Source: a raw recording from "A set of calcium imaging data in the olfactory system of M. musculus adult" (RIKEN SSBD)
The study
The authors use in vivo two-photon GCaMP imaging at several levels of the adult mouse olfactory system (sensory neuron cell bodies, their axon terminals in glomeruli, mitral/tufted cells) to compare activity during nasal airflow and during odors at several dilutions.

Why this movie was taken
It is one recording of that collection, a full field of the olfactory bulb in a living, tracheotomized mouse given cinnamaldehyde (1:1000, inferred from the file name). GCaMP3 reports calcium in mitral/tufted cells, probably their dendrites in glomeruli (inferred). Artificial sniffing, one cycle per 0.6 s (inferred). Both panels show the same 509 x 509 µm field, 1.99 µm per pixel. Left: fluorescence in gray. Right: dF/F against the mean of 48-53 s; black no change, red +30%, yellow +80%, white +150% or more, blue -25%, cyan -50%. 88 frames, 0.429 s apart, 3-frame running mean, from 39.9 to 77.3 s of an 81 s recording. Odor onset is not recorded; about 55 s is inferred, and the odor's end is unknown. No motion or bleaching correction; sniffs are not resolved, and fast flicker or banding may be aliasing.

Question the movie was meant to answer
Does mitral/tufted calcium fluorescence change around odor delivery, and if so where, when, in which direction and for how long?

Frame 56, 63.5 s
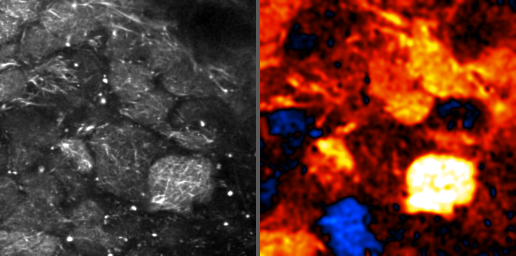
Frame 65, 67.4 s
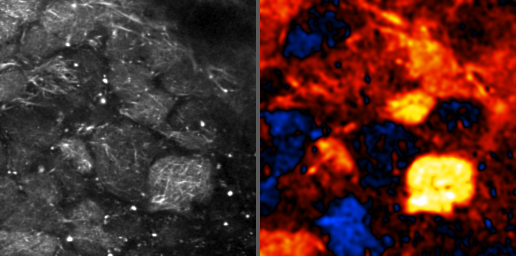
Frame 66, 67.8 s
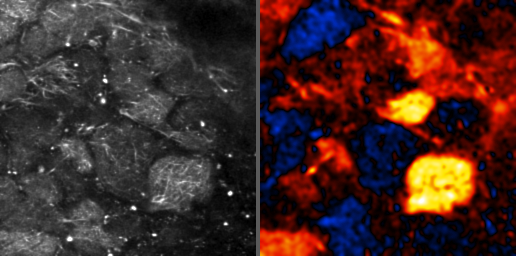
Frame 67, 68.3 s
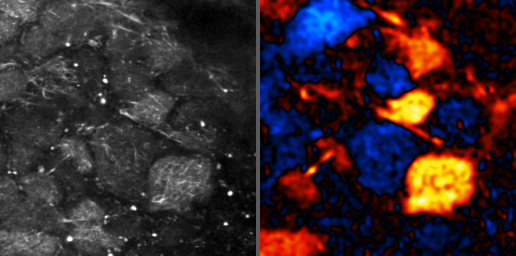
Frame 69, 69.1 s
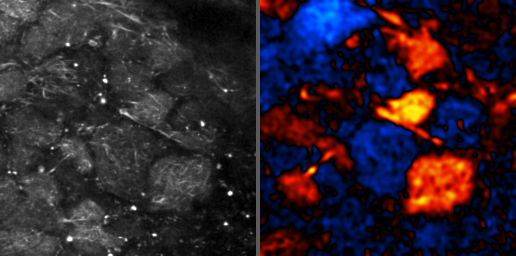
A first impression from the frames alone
A glomerulus strengthens while the rest adapts, overshoots at the common shift, then falls below rest. Seen: signal falls to about 54% by 61.4 s, climbs to nearly 80% by 67.4 s, reaches about 98% at 67.8-68.3 s, declines from 68.7 s and is below baseline by 73.9 s. The late climb runs against almost every other excited glomerulus. Inference: gradual disinhibition as neighbours fade, slow facilitation, or a receptor recovering as nasal odor concentration changes. The extra jump at presumed odor end suggests a partly suppressed drive that is transiently released.

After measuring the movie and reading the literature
A glomerulus outlasts most neighbours after odor ends
In three of three repeats of the same odor, one small smell-processing unit in a mouse's brain stayed active about 3 seconds longer than most of its neighbours, but the late climb and second peak that were reported were strong in only one of the three.

The cause cannot be tested here: odor duration was not varied, and no sensory-terminal or drug recording of this field is available. The climb and second peak are clear in 1 of 3 trials.

Cinnamaldehyde excites most glomeruli in this field at about 55.5 s, and most fade until a common shift near 67.5 s, presumed to be odor end. In the main trial one small rounded glomerulus peaks at 0.89 dF/F, falls to 0.46 by 61.0 s, climbs to 0.74 by 67.4 s, returns to 0.89 as its neighbours collapse, and is below rest by 73.9 s. The first reader described this correctly but omitted the onset peak, so the late maximum only regains the onset level. The field is still, different parts of the glomerulus agree, and its surround falls while it rises.

Two further trials show what is stable. In 3 of 3 this glomerulus is the latest of 8 measured excited glomeruli to fall, at 2.8, 3.7 and 2.8 s after the reference offset. Some small areas and thin processes elsewhere fall as late, so it is not unique. The climb is clear in trial 9, weak in trial 8 and absent in trial 10; the jump is +0.24, +0.06 and -0.10. Subtracting the surround raises all jumps but keeps their order. The undershoot survives a drift correction only in trial 9.

The best account, inferred, is a mixed on/off response of mitral/tufted dendrites with a late component that varies by trial. A receptor-level cause, such as slow odor clearance, remains open. Disinhibition also remains open: one nearby glomerulus was strongest in the trial where the target was weakest, although it was picked afterwards among seven and faded fastest in the trial without a climb. Slow indicator decay fails, because a larger response falls within 0.7-1.1 s. The running mean and sniff aliasing can alter timing by about 0.4 s and small steps, but not make a 3 s delay.

The kind of response is known. The nearest opened paper, PMC8474650, found on-plus-off responses in 28 of 500 mitral/tufted glomerular measurements, absent from inputs. PMC8059884 reported facilitating signals and signals outlasting the odor, and PMC3578271 proved offset-locking in juxtaglomerular cells by varying duration. The source paper could not be opened. What is left is one glomerulus, in one field, whose late climb is clear in one trial of three. Varied odor duration with terminals imaged in the same glomerulus would test it.

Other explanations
1. Peripheral cause (about 25%): slow odor clearance, or a receptor recovering as concentration falls. For: it gives a late fall in every trial, and M/T calcium follows glutamatergic drive (r = 0.87-0.90, PMC8059884). Against: the late peak ranges from 0.5 to 1.0 of the onset peak while the onset peak is stable (1.36-1.44). Not excluded.
2. Disinhibition by a neighbour, the reader's idea (about 12%). My first report said neighbours fade alike in all trials; that was too strong. Six of 7 excited comparison glomeruli differ little, but one nearby (topmid) ranks opposite to the target: mean at 61-67 s 0.97, 0.94, 1.08 against 0.90, 0.95, 0.75 in trials 8, 9, 10. This favours inhibition from that glomerulus, but it was picked afterwards among 7, with n = 3. Its fastest fading is in trial 10, where there is no climb, which speaks against fading as the trigger.
3. Slow GCaMP3 decay (less than 5%). Decay cannot rise, and the larger white glomerulus half-falls after only 0.7-1.1 s.
4. Neuropil or out-of-plane light (less than 5% for the late fall). The ring falls while the core rises. It could mask part of the jump: the measured jump depends on the subtraction weight.
5. Averaging, sampling or display. The running mean and the 0.6 s sniff sampled at 0.429 s (alias about 1.5 s) can shape small steps and shift timing by about 0.4 s; they cannot make a 3 s delay or a 6 s climb. The trial-8 jump and possibly fine peak shape could be affected.
6. Drift as the undershoot: sufficient in 2 of 3 trials.
7. A thin process lit at offset: its jump (0.02, 0.10, 0.21 in trials 8, 9, 10) does not track the core's (0.06, 0.24, -0.10), so it does not explain the core.

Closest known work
Nearest: PMC8474650 (opened, passages read; figures not seen). Same: mouse M/T glomeruli under two-photon; 28 of 500 measurements had both on and off responses and 2 of 500 an off increase followed by suppression, not seen in inputs. Different: repeated pulses and no cinnamaldehyde. Left as new: only a late climb before offset in an adapting glomerulus, clear in 1 of 3 trials.
PMC8059884 (opened): facilitating, adapting and biphasic glutamate signals on M/T dendrites and increases that return slowly after offset, matched by M/T calcium. Different: 2-4 s odors; no adapt-recover-second-peak sequence in the passages read.
PMC3578271 (opened): off responses in juxtaglomerular neurons and in 2% of responding glomerular regions; varied durations proved offset-locking. Different cells and dyes.
PMC11908152 (opened): concentration-dependent non-monotonic M/T glomeruli; bears on falling concentration, not on offset.
PMC4585128 and PMC3610170 (not opened; abstracts only): habituation after prolonged odor, and M/T temporal dynamics.

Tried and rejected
Rejected: motion, repeated frames and saturation; two overlapping compartments in the core, as its parts agree; duplicate recordings.
Withdrawn from my first report after a check: the undershoot as a feature of every trial (1 of 3 after drift extrapolation); neighbours fading alike in every trial (one differs); a 2.5-3.1 s delay measured with a different rule for the target than for neighbours (now 2.8, 3.7, 2.8 s with one rule); and the claim that the late peak varies fivefold (it varies twofold).
Positive control: the same measures find the recovery of the suppressed glomerulus and the upper-left off-dip in all trials.

